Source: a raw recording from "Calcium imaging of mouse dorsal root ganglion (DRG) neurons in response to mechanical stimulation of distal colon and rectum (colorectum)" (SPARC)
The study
Mouse colorectum, spinal nerves and T12 to S1 ganglia are kept alive ex vivo, still connected, in 32–34°C Krebs solution. Whole ganglia are filmed while the colorectum is distended, sheared by fluid flow or exposed to chemicals, to characterise its sensory neurons and locate them among the ganglia.

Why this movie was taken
It is one of many routine recordings, not chosen for its content. It shows the L1 ganglion of a male, 20.1 weeks, saline group; the file name indicates mucosal shear (20–30 ml/min in the record). "lyr2" probably means a second focal layer. VGLUT2 neurons express GCaMP6f (brighter when calcium rises); only a small share of a ganglion's neurons serve the colon. Top: widefield fluorescence, reduced in size. Bottom: aligned field, each spot's rise over baseline relative to its surroundings (black none, white 4%), lightly smoothed; it hides field-wide changes, and focus shifts, movement or debris can light it up. Rings or crescents there are probably dust. 178 frames, 0 to 31.9 s, about 0.18 s apart; one frame in 18 kept, so brief events may be missed. Stimulus onset and scale are not recorded; the record's frame rate and pixel size do not fit this file.

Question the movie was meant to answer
Do any neurons in this ganglion change their calcium signal during the recording, and if so where and when?

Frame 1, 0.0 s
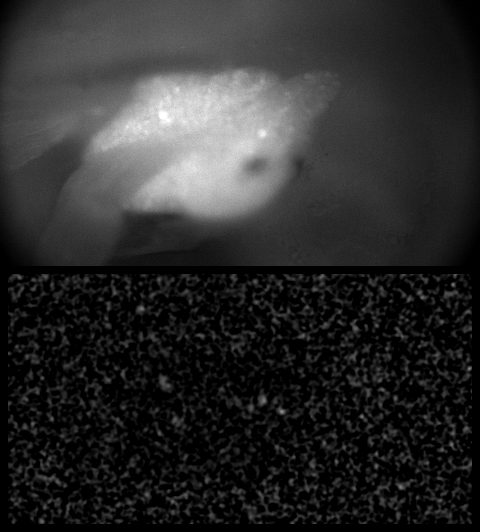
The L1 dorsal root ganglion houses the cell bodies of sensory neurons, each sending one axon branch to the periphery and another to the spinal cord. Here the somata pack into a granular cap along one side and a blurrier lobe on the other. The smoother, dimmer band between them, continuous with the trunk leaving the ganglion, is probably axon bundles, which hold few cell bodies.

In other work, L1 supplies part of the colon through the lumbar splanchnic pathway. Fluid shear across the mucosa would deform endings in the gut wall; if spikes reach the ganglion and invade the soma, voltage-gated channels admit calcium and GCaMP6f brightens. Only a few scattered somata should respond, and a silent ganglion would be a plausible result too.

At the outset most neurons look to be at rest, their glow reflecting resting calcium, reporter level and tissue autofluorescence. Two somata stand out, one in the cap and one near the junction of the lobes; high expression, high resting calcium or poor health could each explain that. Both coincide with faint patches in the change map, with a few small spots nearby, barely above noise. These may be calcium falling from earlier activity, or bleaching or slight movement of bright cells; one frame cannot decide.

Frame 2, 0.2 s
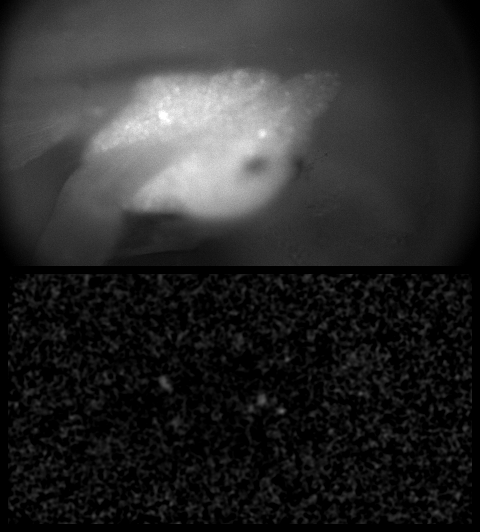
The ganglion shows no new response over this fifth of a second: no soma switches on, and the packed cap and the blurrier lobe look unchanged. The faint signals at the bright cap soma, at the bright soma near the junction of the lobes and at two small spots flanking the latter return in the same places at about the same strength. That repetition makes random camera noise an unlikely source. The isolated spot outside the ganglion beyond the cap is gone, so it was probably noise or debris.

A steady, slight elevation with no visible onset fits a few neurons holding somewhat raised calcium, perhaps left from firing before the recording began. Somatic GCaMP6f signals often outlast this interval, so the lack of decay does not argue against that. Bleaching later in the recording or a small displacement of these bright cells remains equally possible, and nothing here ties them to colonic shear.

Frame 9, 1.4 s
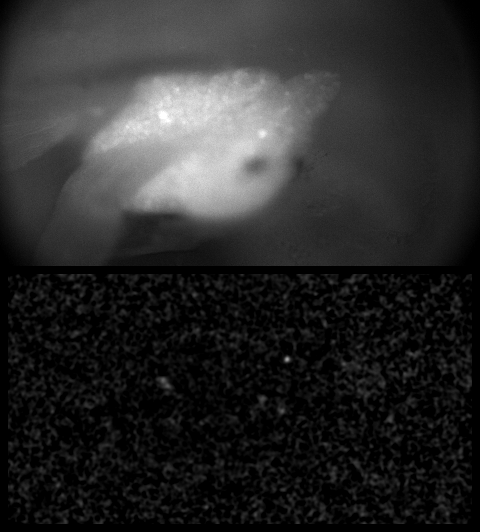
One neuron appears to have raised its calcium, the first change in the recording that looks like a response. It lies at the edge of the cap, where the cap meets the narrow pointed extension of the ganglion. Its signal is indistinguishable from noise at 0.7 s, emerges by 1.1 s, strengthens by 1.3 s and persists at 1.4 s, a rise of about 4% over its resting fluorescence relative to the tissue around it. One spike invading the soma and opening voltage-gated calcium channels could be enough: in this kind of preparation a single action potential usually lifts somatic GCaMP6f by more than 3% (PMC6513768). A short burst would fit as well. The tissue is still to within about a tenth of a pixel up to this point and neighbours stay quiet, so movement is unlikely, though a tiny drifting particle is not excluded. Without a stimulus time the discharge could be shear-evoked or spontaneous.

Meanwhile the bright junction soma's elevation has weakened and one flanking spot has faded, compatible with calcium recovery or bleaching. The rest of the ganglion remains silent.

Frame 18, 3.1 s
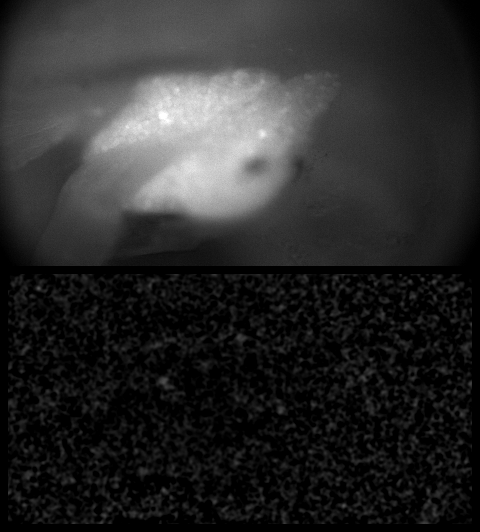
The neuron at the cap's edge has returned to baseline, completing a brief transient. Its signal was already much weaker by 1.8 s, near noise by 2.0 s and lost in noise from 2.2 s through 3.1 s. A rise and fall within about a second, fixed at one spot, strengthens the case for one or a few spikes: channels close, pumps and buffers clear the calcium, and the reporter dims as calcium leaves it. Somatic GCaMP6f usually recovers within 1 to 2 s of a spike in these ganglia (PMC6513768), whereas sustained firing would probably have held the signal up. The neuron does not fire again detectably, so any continuing shear is not driving it steadily.

The whole field, ganglion and debris together, slides by less than half a pixel between about 1.8 and 2.5 s and has begun to return by 3.1 s. The neuron's decline began before this slide, so movement does not explain it. The junction soma's slight elevation sinks into noise during the slide, so movement may share in that change, although its decline had begun earlier. The bright cap soma stays faintly elevated at much the same level as at the start. No other neuron has joined in.

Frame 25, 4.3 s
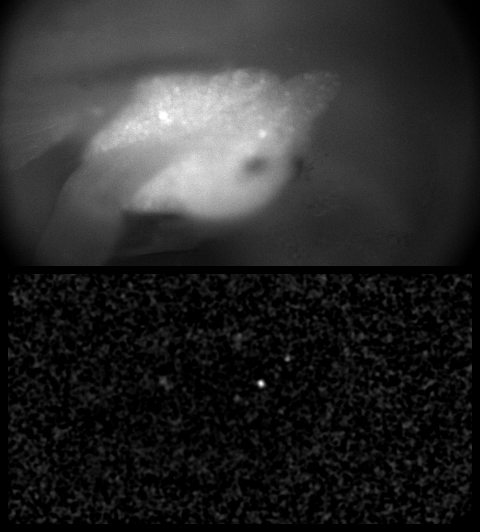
A second neuron has switched on, giving the strongest calcium response so far. Its soma lies just on the cap side of the bright junction soma, but clearly separate from it. The signal is barely detectable at 3.2 s, distinct by 3.4 s, climbs through 3.6 s and is strong from 4.0 to 4.3 s, at about 6% over resting fluorescence relative to nearby tissue. A climb lasting most of a second suggests several spikes, each adding calcium faster than pumps and buffers remove it, rather than one discharge. The levelling at 4.0–4.3 s is present in the fluorescence itself and suggests that entry and clearance have come into balance. The field is still sliding back by a fraction of a pixel, but the response survives realignment and the much brighter junction soma beside it shows no matching change, so movement is unlikely.

A weaker signal emerges at 4.1–4.3 s where the cap meets the pointed extension, at the site of the earlier transient; that neuron is probably firing again. The near-coincidence could reflect a shared stimulus or chance. The bright cap soma remains faintly elevated, and most other neurons stay silent.

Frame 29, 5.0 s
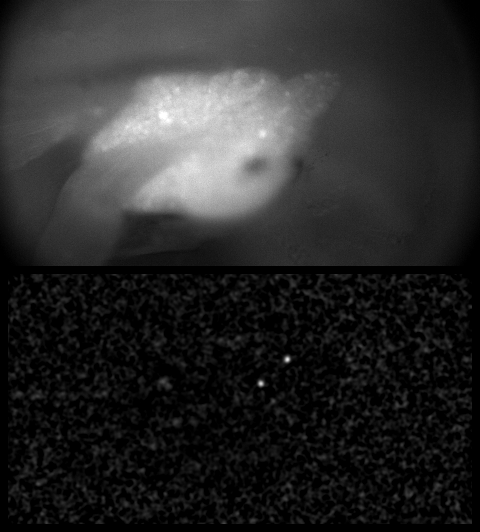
The two active neurons now diverge: the one where the cap meets the pointed extension is gaining calcium, while the one beside the junction soma begins to lose it. The first holds a modest elevation from 4.3 to 4.9 s, then brightens abruptly by 5.0 s. A plateau followed by a step suggests renewed or faster firing, with new calcium entry outpacing clearance; low-rate spiking could have sustained the plateau, though slow GCaMP6f decay may contribute.

The second neuron stays near the display limit through 4.9 s and is clearly dimmer at 5.0 s, so its firing has probably slowed or stopped and pumps are catching up. One dimmer frame is only a provisional start of recovery.

Opposite changes in two fixed, neighbouring somata argue against shared movement or focus drift. They also suggest separate spike trains, though one stimulus could still drive both with different timing. The bright cap soma remains faintly elevated, and no other neuron shows a sustained response.

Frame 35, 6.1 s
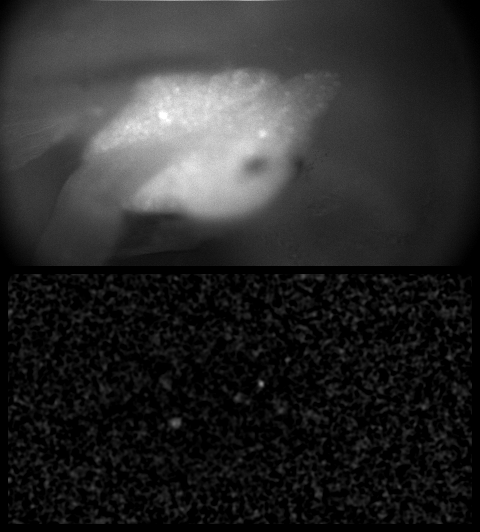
A third neuron appears to be joining in as the cell at the pointed extension recovers. The newcomer lies along the blurrier lobe's border with the probable axon band. Its signal is barely above noise at first, clear by 5.8 s and sustained through 6.1 s. Its broader, softer spot fits a soma deeper or out of focus, with scattered light diluting its calcium rise; slight local movement of that blurred edge is not excluded.

The neuron at the pointed extension stays strong from 5.0 to 5.4 s, fades from 5.6 s and is almost at baseline by 6.1 s. Firing has probably stopped, leaving clearance to dominate, much as after its first transient. The neuron beside the junction soma falls until about 5.4 s, then holds a moderate elevation; occasional spikes may be balancing clearance.

Staggered timing suggests separate discharges, perhaps from endings reached at different moments, but spontaneous firing could look the same. A faint patch between the cap and lobe is too weak to call.

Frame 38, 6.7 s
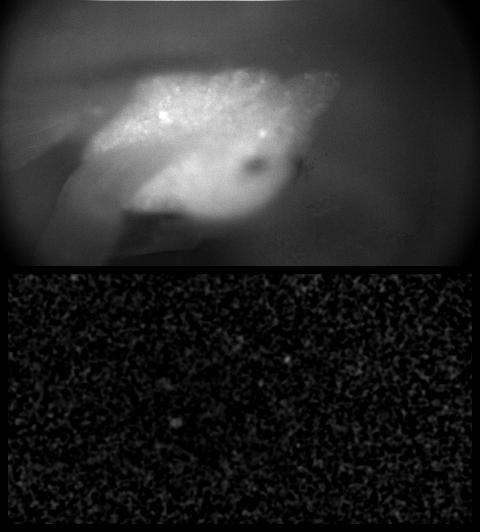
The neuron where the cap meets the pointed extension has probably fired again. Its calcium stays close to noise through 6.5 s, then jumps within one frame to a distinct, moderate elevation at 6.7 s. So sharp a step fits a fresh spike or brief burst opening calcium channels. It is still only one frame, but its return to a site that has already brightened and recovered makes a chance drifting particle less likely. The pattern suggests intermittent discharge rather than steady firing.

The neuron beside the junction soma now recovers: its moderate elevation weakens at 6.3 s and is almost at baseline by 6.7 s. The spikes that probably sustained it have become too sparse to offset calcium clearance.

The third neuron, at the blurrier lobe's border, holds its signal with slight dimming, so firing there may be continuing, although slow decay or a small local shift could look similar. The faint patch between cap and lobe has vanished, and no further neuron has joined.

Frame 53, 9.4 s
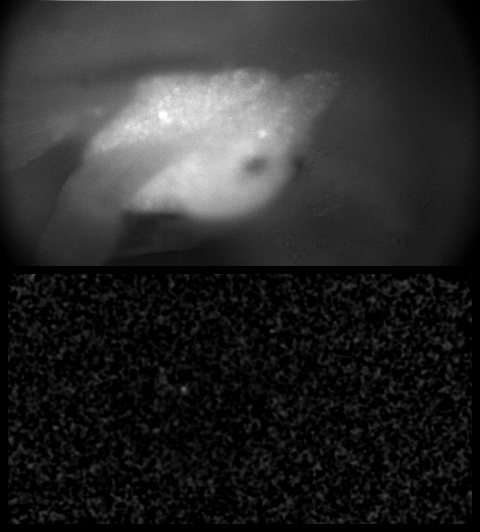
The two neurons that were active have fallen quiet. The cell where the cap meets the pointed extension dims by 7.2 s, brightens again at 7.6–7.9 s and is near baseline by 8.5 s. This second rise supports fresh discharge at 6.7 s followed by another spike or short burst, then calcium clearance. The third neuron, at the blurrier lobe's border, wavers but stays elevated through 8.5 s and is near noise by 9.0 s. A signal lasting nearly three seconds suggests repeated spiking, with its softer focus perhaps contributing to the flicker.

Activity is moving to other cap neurons. A small spot beside the bright cap soma, on its side away from the axon band, builds from about 8 s, peaks at 8.8–9.0 s and has largely faded by 9.4 s. It is a compact spot about two soma widths from the bright soma's centre, and the tissue is now still, so it fits a separate neuron rather than the bright soma's shifting edge. At 9.4 s another spot appears a short distance away, toward the junction; it had a faint hint at 8.1–8.8 s, so a new neuron is plausible but provisional. The cell beside the junction soma stays silent.

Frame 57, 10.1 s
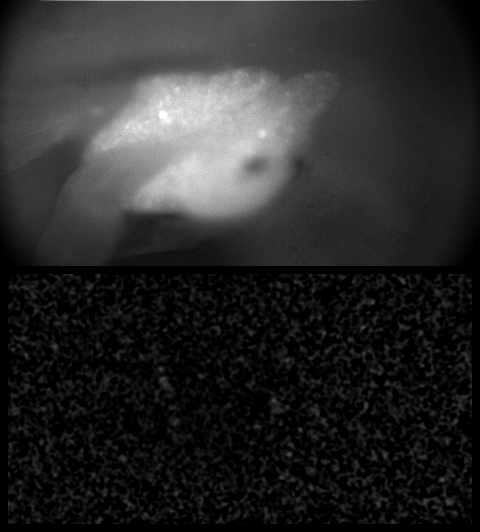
The ganglion is mostly quiet, and the candidate new cap neuron gave at most a brief blip. Its spot is still visible but weaker at 9.6 s and near noise soon after, so if it is real, it fits a single spike or very short burst whose calcium was cleared quickly; so small a signal stays provisional. The neuron beside the bright cap soma fades further in the change map, but its fluorescence remains slightly above its earlier rest, so its calcium has not fully recovered from the 9.0 s rise.

A weak elevation emerges close to the bright junction soma, on the side away from the cap, at about 9.4–9.6 s and holds near threshold through 10.1 s. Low-rate firing of a neuron there is possible, but the signal is far below the earlier responses. A fainter point at the outer margin of the blurrier lobe appears only at 9.9–10.1 s and is not yet an event.

Focus and position show no change beyond noise, so neither explains these weak signals. The bright cap soma keeps its faint, uneven elevation, and the three neurons that responded clearly earlier show no definite renewed firing.

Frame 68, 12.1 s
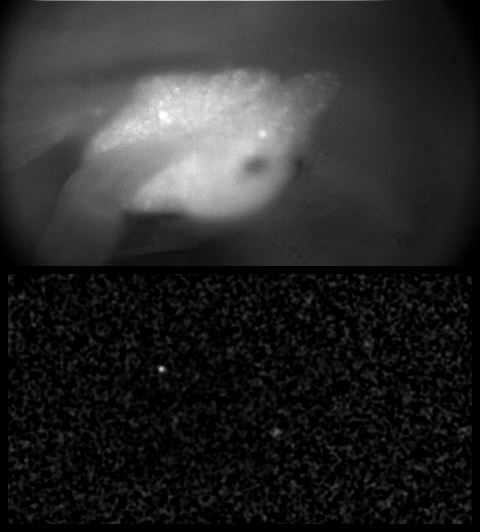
The neuron beside the bright cap soma, on the side away from the axon band, has built up the clearest response since the early discharges. Its calcium rises from a faint signal at 10.1–10.5 s, is distinct by 10.8 s and, with a brief levelling near 11.4 s, reaches about 5% over resting fluorescence relative to nearby tissue at 12.1 s. This slow, maintained climb fits repeated spikes adding calcium faster than it is cleared. It is the same site that rose briefly at 9.0 s. Focus and position stay steady, and equally sharp neighbours stay dark, so the climb belongs to this cell.

The neuron where the cap meets the pointed extension gives another brief transient at 10.8–11.2 s, about 3%, then recovers; that is about what one spike yields. The neuron on the cap side of the junction soma shows a faint elevation from about 11.2 s, near noise. The faint elevation beside the junction soma fades by about 11.7 s, and the point at the lobe's outer margin did not persist. A soft signal inside the blurrier lobe, next to its dark patch, grows from 11.2 s. The patch itself does not shift measurably, so a deep neuron is plausible, though a slow change in the patch could also lighten its edge.

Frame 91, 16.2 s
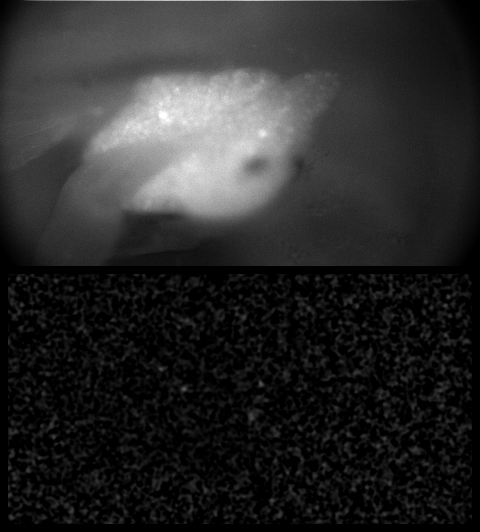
The neuron beside the bright cap soma has passed its peak and largely recovered. Its calcium climbs to a maximum at about 12.8–13.3 s, some 6% over resting fluorescence relative to nearby tissue, falls from 13.5 s to about half by 14.8 s, and lifts slightly again at 15.5–15.9 s before dipping at 16.2 s. Even at that dip its fluorescence stays a little above its earlier rest. About five seconds of strong elevation far outlasts the one-second transient at the pointed extension and fits repeated spiking that thinned, leaving pumps to bring calcium down.

The neuron on the cap side of the junction soma has fired again. Its calcium rises from 13.3 s, peaks at 14.4–14.6 s at a little over half its first response, and is down by 15.0 s, with a further small rise at 16.0–16.2 s. The two cells' elevations overlap, though one is falling as the other peaks. Another cap neuron, nearer the axon band, holds a faint elevation from about 14 s onward at the site of the 9.4 s blip; that recurrence makes a real, weakly firing cell more plausible.

The soft signal beside the dark patch wavers through 16 s, and a second appears at another edge of the patch around 15.7 s. The tissue and patch hold still to within a small fraction of a pixel, so movement alone does not explain them; deep neurons or a slow change in the patch remain possible.

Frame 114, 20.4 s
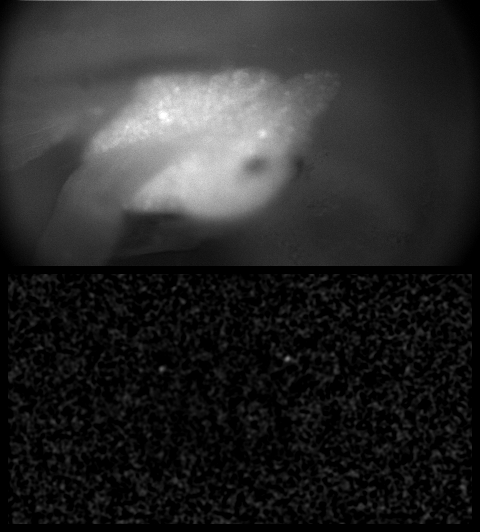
Sensory neurons that discharged earlier are firing again, partly overlapping, rather than a clear new group being recruited. The cap neuron nearer the axon band, faintly raised at 16.2 s, brightens gradually to a peak at 17.7–17.8 s and is lost by 18.9 s; this second clear recurrence makes a real cell likely. During that rise the cell where the cap meets the pointed extension gives a brief transient at 17.3 s. The neuron on the cap side of the junction soma then rises, distinct from 18.7 to 19.8 s and fading by 20.4 s, as the extension cell brightens again from 20.0 s. The neuron beside the bright cap soma rises modestly at 16.6–17.2 s and holds a weak elevation throughout, so sparse spiking or slow calcium recovery probably continues after its long discharge.

Rises and recoveries at fixed somata, while most neighbours stay dark, fit intermittent discharges followed by calcium clearance. Some overlap, but their onsets differ, so the cells probably carry separate spike trains, shear-evoked or spontaneous.

A faint spot toward the cap's trunk end also appears at about 18.2 s and persists, near the limit of detection. A broader, softer signal appears only at 18.2–18.7 s, between the junction soma and the lobe's outer edge. The tissue is steady then, so a brief discharge in a deep neuron is plausible, but a single soft event cannot establish it.

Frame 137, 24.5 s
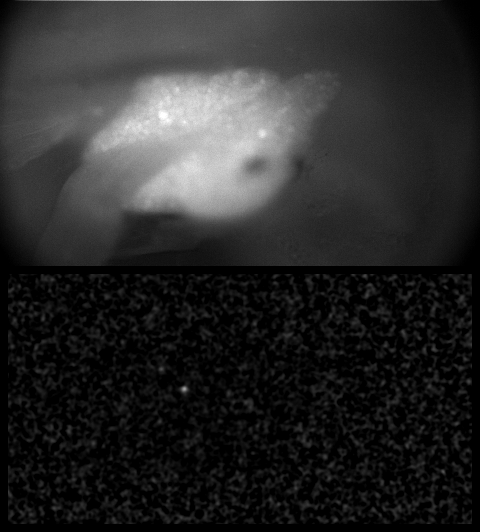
The same small set of neurons keeps discharging in turn. The neuron beside the bright cap soma, only weakly elevated at 20.4 s, is strong at 21.1–21.8 s, dims by 22.3 s and is faint from 23.1 s on. This second burst is smaller and shorter than its five-second discharge, so firing probably thinned sooner and left pumps to clear the calcium. The cell where the cap meets the pointed extension is near noise at 21.1 s, rises again at 21.6–21.8 s and is gone by 22.3 s, fitting two brief discharges; a weaker rise at 23.1–23.2 s may be another spike.

The cap neuron nearer the axon band then switches on at about 23 s, peaks at about 24.2 s at 3–4% over resting fluorescence relative to nearby tissue, and has only just begun to dim at 24.5 s. A rise lasting more than a second suggests several spikes rather than one.

A broad, soft signal appears only around 23.8–24.0 s in the blurrier lobe, deeper into the lobe than the third neuron and clearly apart from it, while the third neuron's own site stays dark. A brief discharge in another deep neuron is plausible, since the tissue is steady, but it is seen only once.

One possible newcomer, toward the cap's trunk end, holds a faint elevation of about 1% across this interval. Its fixed position hints at sparse spiking, but it is too weak to call.

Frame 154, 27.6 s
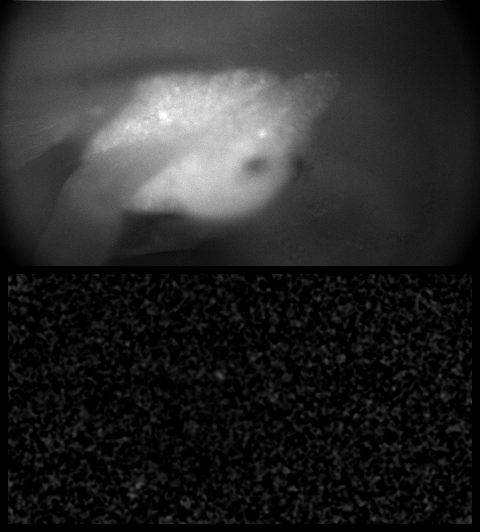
Most of the active neurons return to rest, and the ganglion grows quieter without falling silent. The cap neuron nearer the axon band dims through 25.1 s and is close to noise by 25.6–25.8 s; its discharge has ended and clearance returns calcium to baseline in about one and a half seconds from the peak. The neuron beside the bright cap soma, weakly raised at 24.7 s, fades to the edge of detection, largely completing recovery from its second burst.

The cell where the cap meets the pointed extension probably fires once more at about 26.1 s. The transient is small, about 2% over resting fluorescence relative to nearby tissue, but it lies exactly on that soma, lasts under a second and has the same quick rise and fall as its earlier discharges.

A weak, soft signal at 26.5 s in the blurrier lobe lies away from the third neuron and does not recur. A faint spot in the middle of the cap is visible at 27.0–27.6 s, at one fixed place; sparse spiking is conceivable, but it is too weak to call. The possible newcomer at the cap's trunk end fades after about 25 s.

The lull in the other cells could reflect waning input or a gap between irregular bursts; without stimulus timing, neither can be tied to shear.

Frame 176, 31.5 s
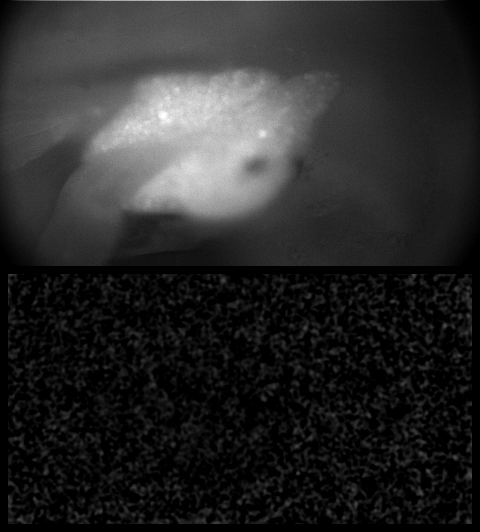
Most of the sensory neurons stay at rest through 31.5 s, close to the end of the recording, but the cell where the cap meets the pointed extension probably discharges once more at about 28.5–28.8 s. Its rise is faint, 2–3% over resting fluorescence relative to nearby tissue, and spans several consecutive frames on the same soma, as a single spike would. The faint mid-cap spot fades gradually and is near noise by about 30 s, and a weak point in the cap on the junction side at 30.3 s does not last. The other previously active somata show no definite new rise, although a single-spike transient could be lost in noise.

The two brightest somata show no lasting elevation in the change map. The core of the bright cap soma is saturated in the display, so its steady glow says little; the unsaturated junction soma, though, tracks its surroundings, which fits high reporter expression or stable resting calcium rather than ongoing discharge. The bright cap soma's early, slowly fading signal could have been bleaching as easily as calcium recovery.

Across the movie, a few fixed neurons, mainly in the cap and near the junction, discharged in separate bursts up to about 25 s and then fell quiet, while the extension cell went on giving brief, sparse transients. Waning shear input, adaptation of the endings or irregular spontaneous firing could explain the lull; without stimulus timing the recording cannot choose between them.

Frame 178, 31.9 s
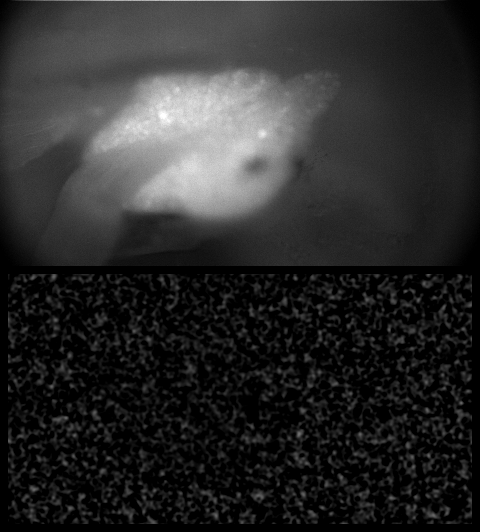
The sensory neurons end the recording at rest: none of the previously active somata rises between 31.5 and 31.9 s. The change map is grainier in the last frame, but equally so outside the ganglion, so this is noise rather than many neurons activating together. A faint mid-cap patch there is no stronger than that grain, and the slight slide of the whole field at about 31.5 s lights no soma.

The cap cells and the junction-side cell have shown no clear discharge since about 25.6 s, roughly six seconds. That exceeds every earlier lull among the responders as a group, none of which lasted much more than a second, but a few irregularly firing cells could still produce such a gap by chance. The neuron at the pointed extension, with probable brief transients at 26.1 and 28.7 s, shows that the ganglion was not wholly silent. The absence of a signal also does not exclude spikes too sparse to lift somatic calcium above noise. Whether these neurons serve the colon, and whether shear drove them, would need stimulus timing or repeated trials in which the same cells respond to the same stimulus.

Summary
Neurons of the L1 ganglion carry signals from peripheral endings to the spinal cord. When spikes invade a soma, calcium enters and GCaMP6f brightens; after firing stops, buffers and pumps bring it back down. Most somata stayed dark in the change map throughout, while a few fixed ones discharged. The neuron where the cap meets the pointed extension gave brief transients all through the recording: 1.1–1.8 s, then around 4.1–5.8, 6.7–7.9, 11.0, 17.3, 20.0–20.5 and 21.6–21.8 s, with probable faint ones at 23.2, 26.1 and 28.7 s. The neuron on the cap side of the junction soma gave a strong response from 3.4 to about 6.5 s and weaker ones at 13.5–14.8 and 18.7–20.0 s. A soft-focus signal at the blurrier lobe's border lasted from 5.8 to 8.5 s. The neuron beside the bright cap soma rose briefly at 9.0 s, then strongly from 10.5 s to a peak near 13 s, and again at 20.4–22.3 s, with weak elevation in between. A cap neuron nearer the axon band peaked at 17.8 and 24.2 s, with a blip at 9.4 s. After 25.6 s only the extension cell probably fired.

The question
Yes: the movie answers clearly that some neurons change, and partly how many, exactly when and why. Four fixed somata in the cap and near the junction rise and recover, best shown at 4.3–5.2, 13, 14.4, 17.3 and 24.2 s; the frames at 0.0 and 31.9 s show no clear response in them. The largest rises are about 6% over rest relative to nearby tissue. Movement does not explain them: the field slid by less than half a pixel around 2–5 s and was otherwise nearly still until a small slide near 31.5 s. The lobe-border signal is probable; signals at or very near that spot in other recordings of this ganglion, more compact with the deeper focus, support a real deep neuron. Sampling every 18th frame may miss short events or blur onset times, and field-wide changes are hidden. Without stimulus timing, the movie cannot show that shear caused any response or that these cells serve the colon. Signals recur at or near several of these sites in other recordings of this ganglion, including distension runs, so activity there is not confined to shear.

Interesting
1. The neurons differ in firing pattern: the cell at the pointed extension gives brief, repeated transients to near the end, each mostly the size and length expected of one or a few spikes (a single spike usually gives more than 3% and recovers in 1 to 2 s, PMC6513768), while the one beside the bright cap soma gives a five-second elevation. They might be different afferent classes, or one class receiving different input. I am confident of the difference in duration, not of its cause. Repeated timed shear, with single-fibre recording and marker staining, would test this.

2. The discharges are mostly staggered in onset, with overlaps near 4–5, 14, 17 and 20 s. Endings may be reached in sequence, or the cells may fire spontaneously. My confidence in separate spike trains is moderate. Full-rate traces compared with time-shuffled ones, with and without flow, or with the peripheral nerve blocked, would distinguish these.

3. Clear responders lie in the cap and near the junction, which might suggest clustering of related neurons. My confidence is low, because the blurrier lobe is out of focus here and recordings at another depth show compact signals in it. Imaging several depths, with retrograde tracer from the colon, would test it.

